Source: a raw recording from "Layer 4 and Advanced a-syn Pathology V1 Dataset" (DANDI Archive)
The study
Alpha-synuclein preformed fibrils, which seed Lewy-like aggregates, were injected into mouse primary visual cortex (V1), and neuronal calcium was imaged there in vivo months later. One part follows layer 4 in Scnn1a-Cre:GCaMP8s mice at 3-6 months; another uses Thy1-jRGECO1a mice at an advanced stage.

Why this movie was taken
It is one of many recordings in the collection, not chosen for its content, and may be uneventful. It is a spontaneous activity run in live mouse 1085, 4 months after injection; the file does not say whether this mouse got fibrils or was a control. Two-photon imaging of GCaMP8s, mainly in layer 4 excitatory neurons, which brightens when they fire and does not label aggregates. Left: fluorescence, fixed contrast. Right: same field, dF/F against each pixel's 30th percentile in this clip, black 0% to white +179%; fine speckle is noise, embossed edges are tissue motion. The excerpt is raw frames 1258-1857 of 3000 at 10 Hz, 4 averaged per frame (0.4 s), 150 frames, 0 to 59.6 s; fast events are blurred. Frames were rigidly aligned and smoothed; bleaching is not corrected. Scale not recorded; the view may be rotated or mirrored.

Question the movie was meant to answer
Which cells, if any, change in calcium signal during a spontaneous run, when, and are changes shared or separate?

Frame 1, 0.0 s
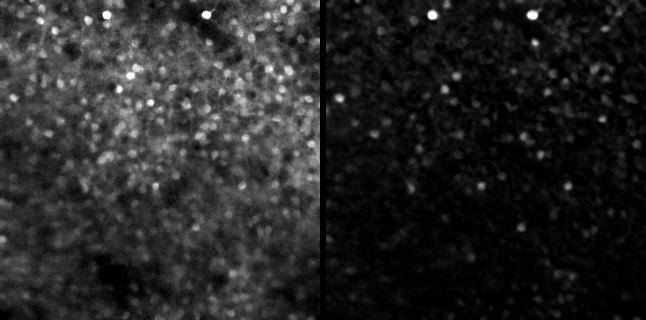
This is a sheet of living mouse visual cortex, mainly layer 4 excitatory neurons, small closely packed cells that in normal cortex receive thalamic input, excite one another and pass activity toward layer 2/3, while local inhibitory neurons, not targeted here, keep firing sparse. When a neuron spikes, calcium enters through voltage-gated channels, binds GCaMP8s and raises its fluorescence; the signal then falls as calcium is pumped out and unbinds. With no stimulus programmed, the run probes what the network generates itself, presumably shaped by arousal and movement. Fibril-seeded aggregates could disturb synapses and excitability, but they are unlabelled and this mouse's treatment is unknown, so nothing here can be assigned to pathology.

The network is already active as the clip opens, but unevenly. Two somata stand far above their own low levels, one with a thin process also filled with signal, so these have probably just fired bursts. A few dozen scattered cells are moderately raised, while most of their neighbours sit near baseline, which argues against a field-wide synchronous event at this moment. The hazy fluorescence between somata is probably neuropil, and the dark gaps probably vessels. Resolved cells thin out across half the field, perhaps from a tilted plane or weaker expression. One frame cannot separate rising from decaying calcium.

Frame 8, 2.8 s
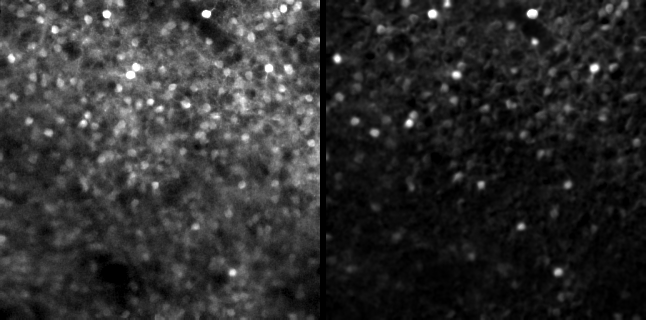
Individual neurons are being recruited one after another while others fall quiet, so spontaneous firing is staggered rather than a shared burst. A soma at the field's edge starts rising by 0.8 s, and another in the dense region jumps by 1.6 s, then eases slightly. Two touching cells climb between 0.8 and 2.4 s, one much more strongly, and a distant soma joins only at 2.4-2.8 s. A cell in the sparse half builds up gradually from about 0.4 s, so these onsets form no obvious travelling wave. Meanwhile, several cells raised at the start fade, as expected when firing drops and calcium is cleared. The touching pair may share input, though spillover of signal between them is possible.

The two brightest somata stay high throughout. GCaMP8s usually decays in under a second, so ongoing firing now fits better than the single recent bursts suggested earlier, though display saturation could hide some decline. The fine embossing between cells is mostly tissue motion.

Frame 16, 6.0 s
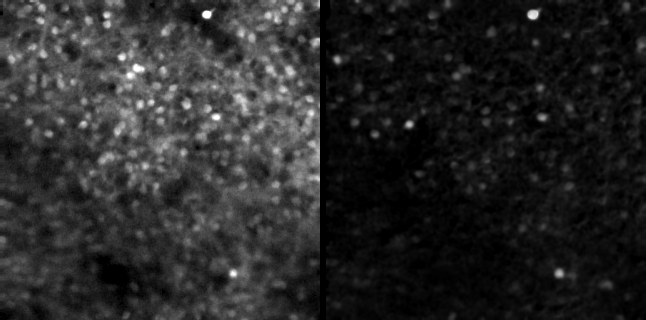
Most of the active neurons keep firing through 5.2 s while some taper off, still cell by cell. Several bright somata in the dense region fade over one to two seconds, but others, including the soma at the field's edge and the cell in the sparse half, hold their calcium. A new one joins by 4.0 s and stays raised, so recruitment has not stopped. In the touching pair, the stronger cell drops by 4.0 s, then brightens again at 5.6 s while its partner stays weak. If that second rise is firing and not displacement, spillover or shared input is a poor account of it.

The abrupt, widespread dimming of somata between 5.6 and 6.0 s is probably not network silencing. The background between cells is no lower at 6.0 s than at 5.2 s, yet the tissue blurs, the somata shift slightly, the bright cell's process shortens, and some cells vanish as others appear, so the brain has probably moved in depth, perhaps because the mouse moved. The hazy rise at 5.6 s may be neuropil activity or the same motion. The soma with the process remains high, consistent with continued firing, whereas the other of the two strongest fades from about 3.6 s, before the shift.

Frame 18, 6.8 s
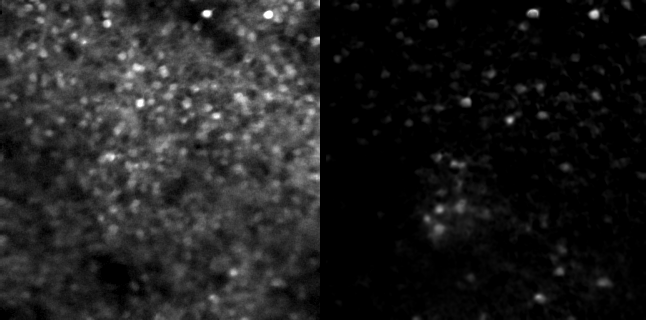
A small neighbourhood of neurons now becomes active together, the first clear local grouping in this clip. At the border between the dense and sparse regions, several nearby somata that were near baseline at 6.0 s show only faint rises at 6.4 s, then brighten together by 6.8 s. A diffuse glow surrounds them, probably calcium in their dendrites and axons or in slightly out-of-focus cells. Shared thalamic input or local recurrent excitation could recruit such a patch, but at 0.4 s per frame their firing order is unresolved.

Elsewhere recruitment stays scattered: one soma near the field's edge and another in the dense region rise at 6.4 s, and others, including one deep in the sparse half, join at 6.8 s. Several earlier active cells fade.

Tissue is still moving at 6.8 s, with distorted somata and darker surroundings, so some dimming is unreliable. Motion may also contribute to the patch, although its confined rise favours real activity.

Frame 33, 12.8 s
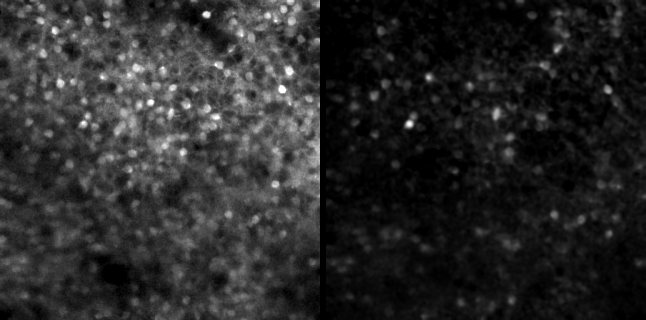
The patch of co-active neurons quiets, the whole field passes through a brief lull, and firing then resumes in other cells. The patch's somata peak again at 8.4 s, with another bright among them, then decline to about a fifth of that by 10.4 s. They remain visible when the tissue sharpens at 9.6 s, which strengthens the case for real local activity. Staggered firing lasting seconds fits better than one shared spike volley.

The background in both halves falls to about three-quarters of its level before the motion and few somata stay raised. Refocusing may contribute, but the low lasts until 10.4 s and lifts by 11.2 s in similarly sharp views. A shared drop in neuropil calcium soon after the movement is therefore likely; neuropil activity in V1 is known to be coherent over at least 200 µm [PMC5519560].

As the field recovers, one cell of a touching pair brightens strongly by 10.8 s, its neighbour only weakly. An elongated soma rises from 10.8 to 12.8 s, and two cells near it follow at 12.0-12.8 s. Meanwhile, the long-bright soma beside the vessel fades between 10.0 and 12.8 s, too slowly for GCaMP8s decay alone.

The neuropil brightens further from 12.0 to 12.8 s, even across the sparse half, probably reflecting broader synaptic drive, perhaps from arousal.

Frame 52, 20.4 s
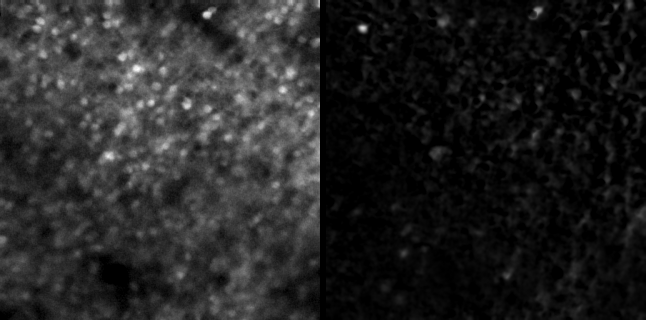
Firing becomes a sustained relay among individual neurons, until tissue motion hides it. Beside the elongated soma, one cell rises from 14.0 s and is brightest at 18.0 s. Another close by is strongest at 14.4-15.6 s, then declines. A lone soma deep in the sparse half switches on by 15.2 s and stays raised to 19.2 s, while a cell near the vessel climbs between 16.8 and 18.0 s as the earlier touching pair fades. Such offset, seconds-long episodes suggest repeated spiking in individual cells, probably under shared background drive but with different inputs or excitability.

The neuropil rise noted at 12.8 s recedes for about a second at 13.6 s, then returns by 14.8 s and is higher still at 16.4-16.8 s across both halves, so a broad drive waxes and wanes while the somata keep their own timing.

Motion begins around 17.6 s, blurring most somata by 20.4 s. In a briefly sharp view at 20.0 s several cells bright at 17.6 s have fallen to half or less, so part of this set has probably stopped firing, though a change in depth could contribute. The background is still high, so the apparent collapse at 20.4 s is not network silencing. A soma at the field's edge that saturates in that sharp view at 20.0 s and holds at 20.4 s is more likely a new response than a displaced cell.

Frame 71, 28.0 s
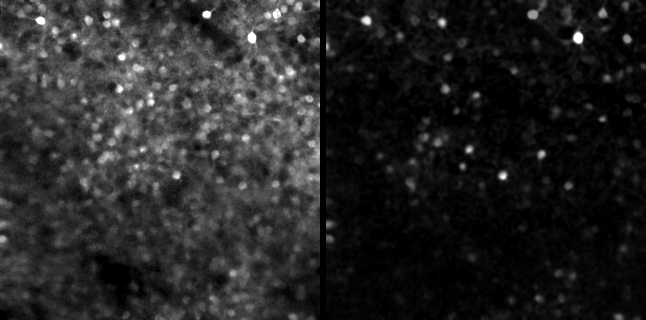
Once the movement eases, layer 4 drops into a lull, then rebuilds through overlapping, seconds-long episodes in largely different neurons. In the sharp view at 22.0 s the background in both halves has fallen to about three-quarters of its 15-17 s level and only about 3% of the resolved somata are strongly raised, down from 9%. This second lull after motion suggests that movement or the accompanying change in arousal ends with reduced shared drive; in other work, arousal depolarises V1 and then hyperpolarises it [PMC5883328].

A few cells fire through the lull. A soma at the field's edge is bright from 21.6 s and eases by 26.8 s. In the dense region, one cell peaks at 24.0 s with a process visible, then fades. Across the vessel, another is faint at 24.0 s, climbs through 25.6 s and reaches display saturation by 26.4-26.8 s, probably as spikes accumulate faster than calcium is cleared.

Several separated cells near the dense-sparse border ramp up together between 25.6 and 28.0 s, alongside a loose group of weaker neighbours. The soma beside the vessel also rises again, and the neuropil steps up across both halves at 27.2 s, although few sparse-half cells respond. This overlap suggests growing shared drive, perhaps thalamic or recurrent, layered on separate cell timing.

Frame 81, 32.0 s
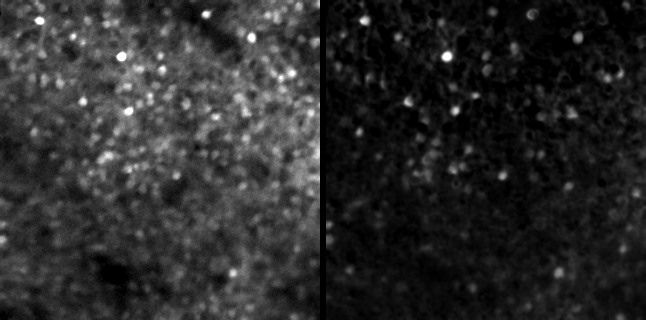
The network holds one set of active neurons almost unchanged until 30.0 s, then shifts toward another. The cells near the dense-sparse border and the saturated soma across the vessel keep nearly level signals, so the growing drive suggested at 28.0 s did not build further. Because GCaMP8s usually decays quickly, this plateau suggests continued spiking, although a steady focal plane that raises these cells above their clip baseline could contribute.

From 30.8 s, a modestly raised soma in the dense region brightens abruptly, with fine processes visible, and saturates by 31.2 s. This probably reflects a strong burst that fills its dendrites with calcium. Two nearby cells follow, one from 31.2 s and another at 32.0 s, while several earlier active cells dim. The staggered onsets favour separate inputs over a common volley.

Tissue shifts at 30.8 and 32.0 s, but some new responses persist through the sharper view at 31.2 s. The late dimming across the vessel and brightening in the sparse half remain uncertain.

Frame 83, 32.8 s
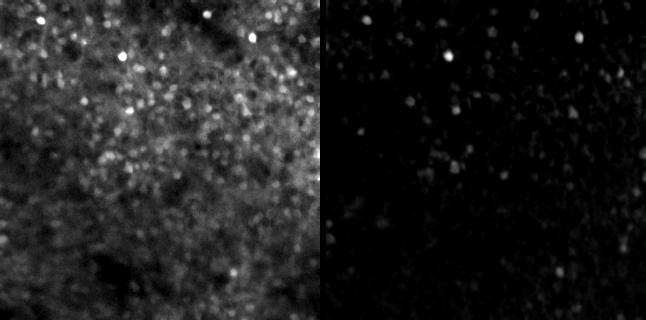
Most of the recently active layer 4 neurons dim together while a few hold their calcium high, so the network probably relaxes toward sparse firing. Several moderately raised somata in the dense region and at its border with the sparse half weaken stepwise through 32.4 and 32.8 s. That pace fits GCaMP8s decay after spiking slows. The soma that burst at 31.2 s stays near saturation, which suggests continued firing, and its later-recruited neighbour eases. One cell near the border holds its signal better than those around it, so the decline is not uniform.

The neuropil also falls to baseline, and the late brightening in the sparse half recedes, consistent with a brief shared drive ending as the movement subsides, the same order of events that preceded the lulls at 10.0 and 22.0 s. The tissue is still settling, so a change of focus may account for part of this loss of haze.

The soma across the vessel brightens again by 32.8 s, so its dimming at 32.0 s was probably largely motion, though renewed firing is possible.

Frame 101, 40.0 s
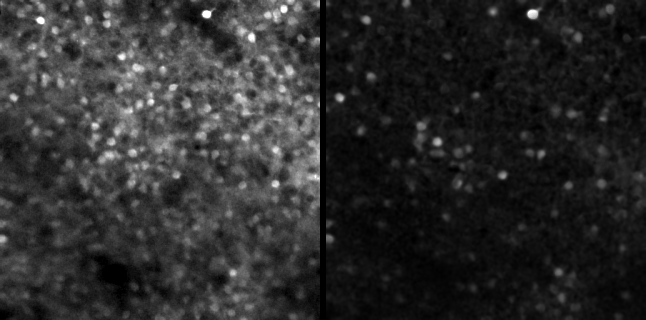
The network falls to its quietest point by 34.0 s, then rebuilds activity, largely through neurons that were active before. At 34.0 s the somata stay sharp and in place, yet only about 2% are strongly raised, down from 9% at 27-30 s, so the relaxation seen at 32.8 s was probably a real lull. The background in both halves falls to about three-quarters, whereas the somata together keep almost 90% of their contrast over their surroundings, so much of the lull lies in shared neuropil calcium. Refocusing is a weak explanation, because the haze keeps falling after the tissue sharpens at 33.2 s and returns by 34.8 s with little change in focus. An overall brightness change is also unlikely, since it should have scaled somata and background alike.

At 34.8 s a border soma jumps close to saturation, then decays over several seconds, while the soma across the vessel recovers until 36.4 s and later fades. The soma beside the vessel follows, with its process filling by 37.6 s and near saturation through 40.0 s, while the earlier burst cell dwindles. Such handovers again favour separate inputs over a common volley.

Meanwhile, a cluster of border somata builds gradually from 34.4 to 40.0 s, suggesting local shared drive. The field-wide haze also rises from 38.8 s, probably neuropil activity, although slight refocusing is possible.

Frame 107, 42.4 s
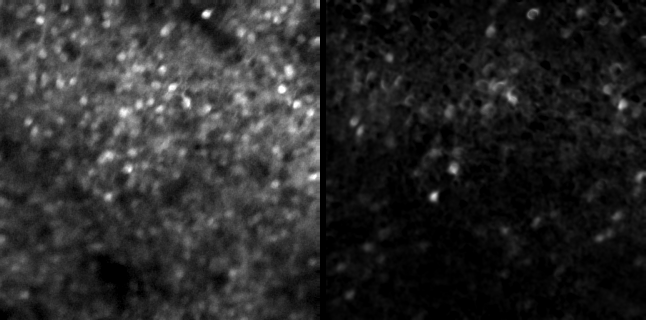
The border cluster that was building at 40.0 s breaks up, and a few neighbouring cells take over, although brain motion obscures much of the handover. Its brightest soma drops by 40.4 s. Nearby, another soma emerges at 41.2 s, strengthens by 41.6 s and stays raised, while a second, toward the sparse half, climbs steadily from a faint signal at 41.2 s to a bright one at 42.4 s. Because both persist through changing distortion, real spiking is likely, again with offset onsets rather than a common volley.

The soma beside the vessel loses its near-saturated signal within one frame. Displacement probably exaggerates that drop, but it is still only modestly raised in the steadier view at 41.6 s, so its firing has probably slowed.

Smearing at 40.8 and 42.0 s suggests repeated brain movement, perhaps from the mouse moving. The process-bearing soma and nearby bright patches appearing in the dense region at 42.4 s could be new firing or cells shifted into focus, and the wider dimming cannot be read as silencing.

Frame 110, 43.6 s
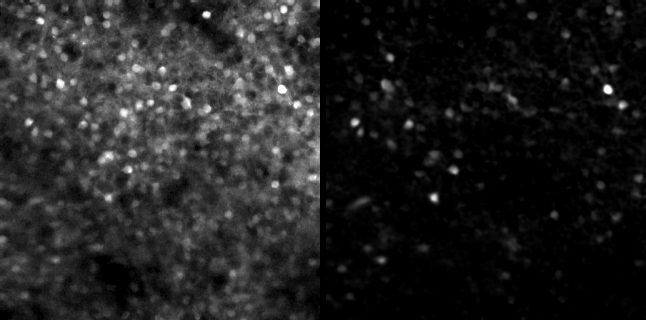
Activity settles back into separate neurons as the tissue steadies. The two border somata that emerged at 41.2 s stay bright through the sharper views, which strengthens the case for continued spiking; the one toward the sparse half remains stronger, while the other eases slightly.

New recruitment is again staggered. A soma on the far side of the dense region, moderately raised at 42.8 s, nears display saturation by 43.2 s and holds there, probably from a burst. Another, almost absent at 42.8 s, climbs through 43.2 s and is clearly bright by 43.6 s. In a closely spaced pair, one cell strengthens as its partner weakens, so their firing separates despite their proximity.

The process-bearing soma is bright at 42.8 s but fades by 43.2 s. That sharper view makes brief firing plausible, although residual movement could contribute. The diffuse patches around it largely dissolve with refocusing, so much of that earlier brightening was probably displacement. An elongated signal in the sparse half may be a process or tissue shift.

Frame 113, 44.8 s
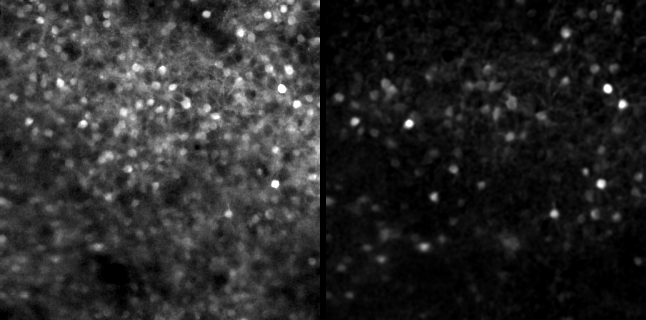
Layer 4 firing is handed over again, this time with several neurons ramping up in the same second while the tissue is fairly steady. Along the dense-sparse border, on the same side as the near-saturated soma, one cell climbs stepwise from faint at 43.6 s to near saturation at 44.8 s. A second nearby brightens with a short process visible, and weaker neighbours emerge from 44.0-44.4 s. These overlapping ramps suggest a shared local drive that each cell converts into different amounts of spiking.

Recruitment also reaches distant cells: one in the dense region saturates by 44.4 s, one beside the vessel brightens mainly from 44.4 s, and one in the sparse half rises by 44.4 s and holds. The near-saturated soma stays high as its neighbour catches up, so both are probably still firing.

Meanwhile, the two border somata active since 41.2 s fade gradually, as expected when spiking slows. The faint rise in neuropil by 44.8 s fits broader input, though slight refocusing could contribute. The elongated sparse-half signal disperses, favouring tissue shift.

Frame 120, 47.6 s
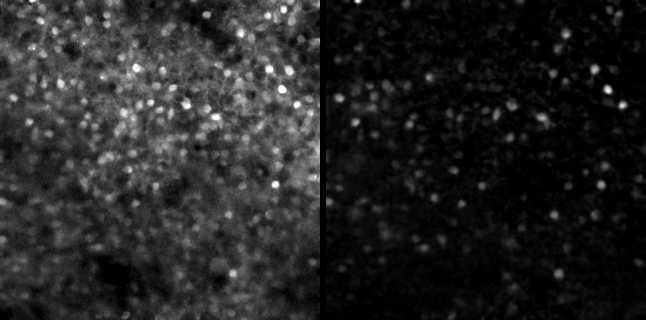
The shared ramp of 44.8 s ends as these neurons taper off at their own pace and a few others take over. The dense-region cell that had saturated weakens first, from 45.6 s; the border cell that had just climbed dims stepwise from about 46.4 s, and its process-bearing neighbour and the sparse-half cell also sink. Declines lasting one to two seconds are slower than GCaMP8s decay alone, so spiking probably thins out gradually. The two neighbouring near-saturated somata outlast them, easing only at 47.2-47.6 s, consistent with prolonged firing.

A cell close to that pair rises by 46.4 s and keeps strengthening, while another in the dense region brightens from 46.8 s with a short process visible. Deep in the sparse half, a lone soma appears mainly at 47.6 s, so its burst is probably just beginning. These offset onsets again favour separate inputs.

The neuropil haze drops by 45.6 s, as expected if the broader drive ended, although slight refocusing could contribute.

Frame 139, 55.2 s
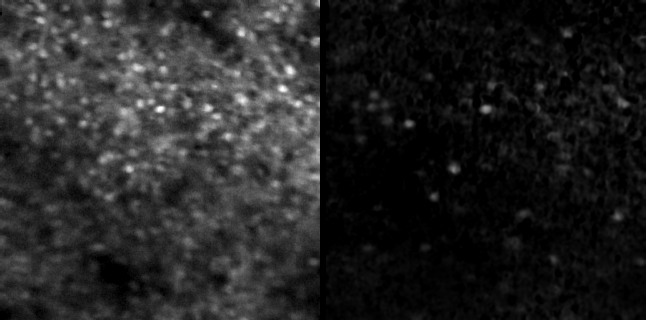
Layer 4 firing continues as separate episodes in a set of cells that changes little until 53 s, most strongly in one cell of a touching pair, before brain motion obscures the network. This is the same neuron that saturated at 44.4 s, now recruited again. It rises from a weak signal at 47.6 s to near saturation at 50.0 s, sags to about half that at 50.8-51.6 s while the tissue is still sharp, then rebounds at 52.0 s and saturates by 53.2 s, probably repeated bursting. Its neighbour brightens only modestly, peaking near 52.0 s, so their outputs differ despite possible shared input.

Nearby, a loose group of somata stays moderately raised through 52.8 s in a diffuse glow, suggesting weak shared local drive. The formerly near-saturated pair fades stepwise, as expected when spiking slows. The lone sparse-half soma was not starting a sustained burst, as suggested at 47.6 s: it weakens from 48.8 s and is down to half by 50.0 s, while another nearby briefly brightens at 49.6-50.0 s.

Distortion begins at 54.0 s and is severe from 54.8 s, while the background is only slightly lower at 55.2 s, so the final widespread dimming is not evidence of silencing, and the newly bright dense-region soma may be displaced.

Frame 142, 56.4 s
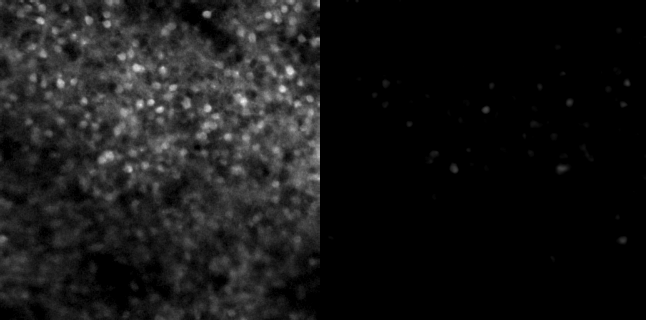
Layer 4 is in a real lull as the tissue returns to focus, with only a few neurons still carrying raised calcium. By 56.4 s the somata are sharp again, yet most sit near baseline, much as at 34.0 s. The widespread quiet that motion left uncertain at 55.2 s is therefore probably genuine reduced firing, although the haze falls as the plane sharpens, so refocusing may exaggerate it.

The dense-region soma that I suspected was displaced keeps its place and signal through refocusing, so it more likely fired, and it dims by 56.4 s. A border soma likewise persists to 56.0 s, then weakens, while a smaller cell near it fades stepwise to almost nothing, as expected when spiking stops and calcium is cleared.

Another border soma holds a modest signal from 55.6 s, and one in the sparse half is still raised at 56.4 s. These survivors are scattered, which suggests residual separate firing, not shared drive.

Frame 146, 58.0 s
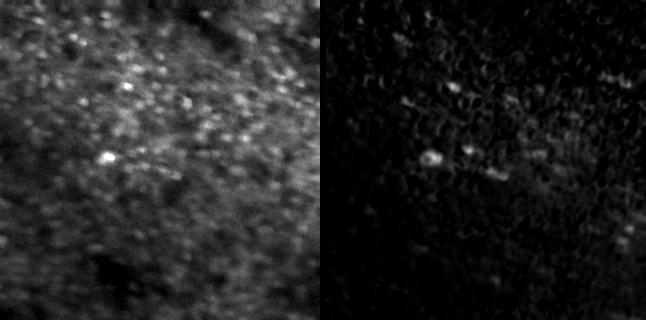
The lull starts to lift at one spot on the dense-sparse border, where two touching somata raise their calcium before the brain moves again. Both are faint at 56.4 s and clearly raised by 56.8 s, while the tissue is still fairly sharp. Their combined signal keeps growing to 58.0 s, so real, repeated spiking is likely. They may share input, but blur soon merges them and hides how much each contributes. The scattered survivors of the lull fade meanwhile, as expected when their spiking stops.

From 57.2 s the tissue blurs, and by 58.0 s it is streaked. A dense-region soma and a small one beside the pair appear at 57.6 s and strengthen in place, which favours firing, although cells shifted into focus could look the same. The elongated signal nearby is probably a smeared soma. Haze also builds toward one side of the field. In other work, movement and arousal raise V1 activity, so genuine neuropil drive is possible, but displacement is equally plausible.

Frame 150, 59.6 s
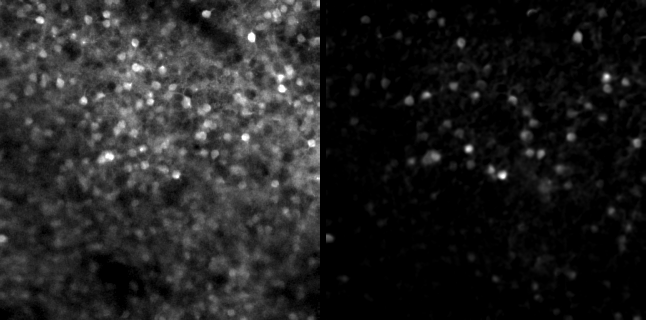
Layer 4 has left its lull: as the tissue refocuses from 58.4 s, many neurons carry raised calcium, a few strongly and most weakly. The small soma beside the touching pair nears saturation by 58.8 s and holds to the end, so it was probably firing rather than displaced. The elongated signal resolves into two neighbouring somata, one much brighter, correcting my reading of a single smeared cell. The touching pair itself fades steadily, as expected when spiking slows.

In the dense region, the soma that appeared at 57.6 s weakens, while another emerges nearby at 58.8 s and eases. The soma across the vessel comes up at 58.4 s and stays raised, whereas the one beside the vessel remains weak. Ten of the 25 strongly raised cells were also raised at 25-30 s and none at 44-53 s, so an earlier set has partly returned, either as a re-engaged group or because the brain settled at the earlier depth. The breadth suggests growing shared drive, possibly linked to the movement, with each cell responding differently. The one-sided haze mostly clears at 58.4 s, favouring displacement over neuropil drive.

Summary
In layer 4, excitatory neurons turn thalamic and recurrent input into spikes, and GCaMP8s reports the calcium that follows. Here, spontaneous firing moved among scattered neurons in episodes lasting about one to several seconds, with roughly a tenth of the resolved somata strongly raised in active periods. One set of cells held from 0.0 to 5.2 s. A local patch near the dense-sparse border brightened at 6.4-6.8 s. Other sets were active at 12-17, 25-30, 35-40 and 44-53 s, with overlapping ramps at 25.6-28.0 and 44.0-44.8 s and a burst that apparently filled fine processes at 31.2 s. Brain motion came in bouts around 6-9, 18-24, 30-33, 40-42 and 54-58 s and separated most of these periods. Near the end of four of them the field went quiet, at about 10.0, 22.0, 34.0 and 56.4 s: background fell to about three-quarters in both halves and only 2-3% of somata stayed strongly raised. No such lull followed the bout at 40-42 s. Many mostly weak responses had returned by 59.6 s. While the tissue is blurred, dimming cannot be read as silencing.

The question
The movie answers this partly. Many neurons change calcium, mostly with separate timing. The soma beside the vessel is strong at 0.0 and 40.0 s but low at 12.8 and 47.6 s, when other cells are raised, and neighbours often diverge, as in the touching pair at 48.8-54.0 s. Sharing appears at three scales: locally, in the patch at 6.8 s; among separated cells, in the ramps at 25.6-28.0 and 44.0-44.8 s; and across the whole field, in the lulls and in a neuropil haze that rises and falls in both halves together. The shared change is mostly in this background: at 34.0-34.8 s it recovered by about a quarter while somata gained only 7% in contrast over their surroundings, so part of the apparent soma dimming in a lull is the background they sit in. No clear field-wide synchronous burst or travelling wave was seen. Motion, focus changes and 0.4 s averaging leave exact onsets and weak correlations uncertain. Nothing can be assigned to alpha-synuclein pathology.

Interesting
1. Sets of neurons return. Of 31 cells strongly raised at 12-17 s, 20 are raised again at 44-53 s, where about 3 are expected by chance, but only 2 at 25-30 s. A different set is shared between 25-30 and 35-40 s and partly returns at 59 s. These could be recurring ensembles, as tracked in layer 2/3 of visual cortex [PMC8376248]. However, most switches fall at motion bouts and the dark, inactive tissue features alternate slightly in the same pattern, so small depth shifts could contribute. I am confident of the recurrence but not of its cause. Extract depth-corrected traces from the full run and compare repeats with time-shuffled data.

2. Some neurons keep calcium high for seconds, which suggests sustained spiking, since GCaMP8s usually decays faster. I am moderately confident of the duration but less so of the cause: high excitability, strong input and slow calcium clearance are all possible. Test with cell-attached recording during imaging, and compare fibril and control mice with aggregates labelled afterwards.

3. Four of five motion bouts are followed by a field-wide lull. In other work arousal depolarises V1 and then hyperpolarises it [PMC5883328], which would fit, although locomotion in darkness leaves most V1 excitatory cells unresponsive [PMC5030095]. Neither movement nor pupil was recorded here, so brain motion is only a proxy, and confidence is moderate for the lull but low for its cause. Align activity to running and pupil size, using a calcium-insensitive fluorophore to rule out motion and blood-volume effects.

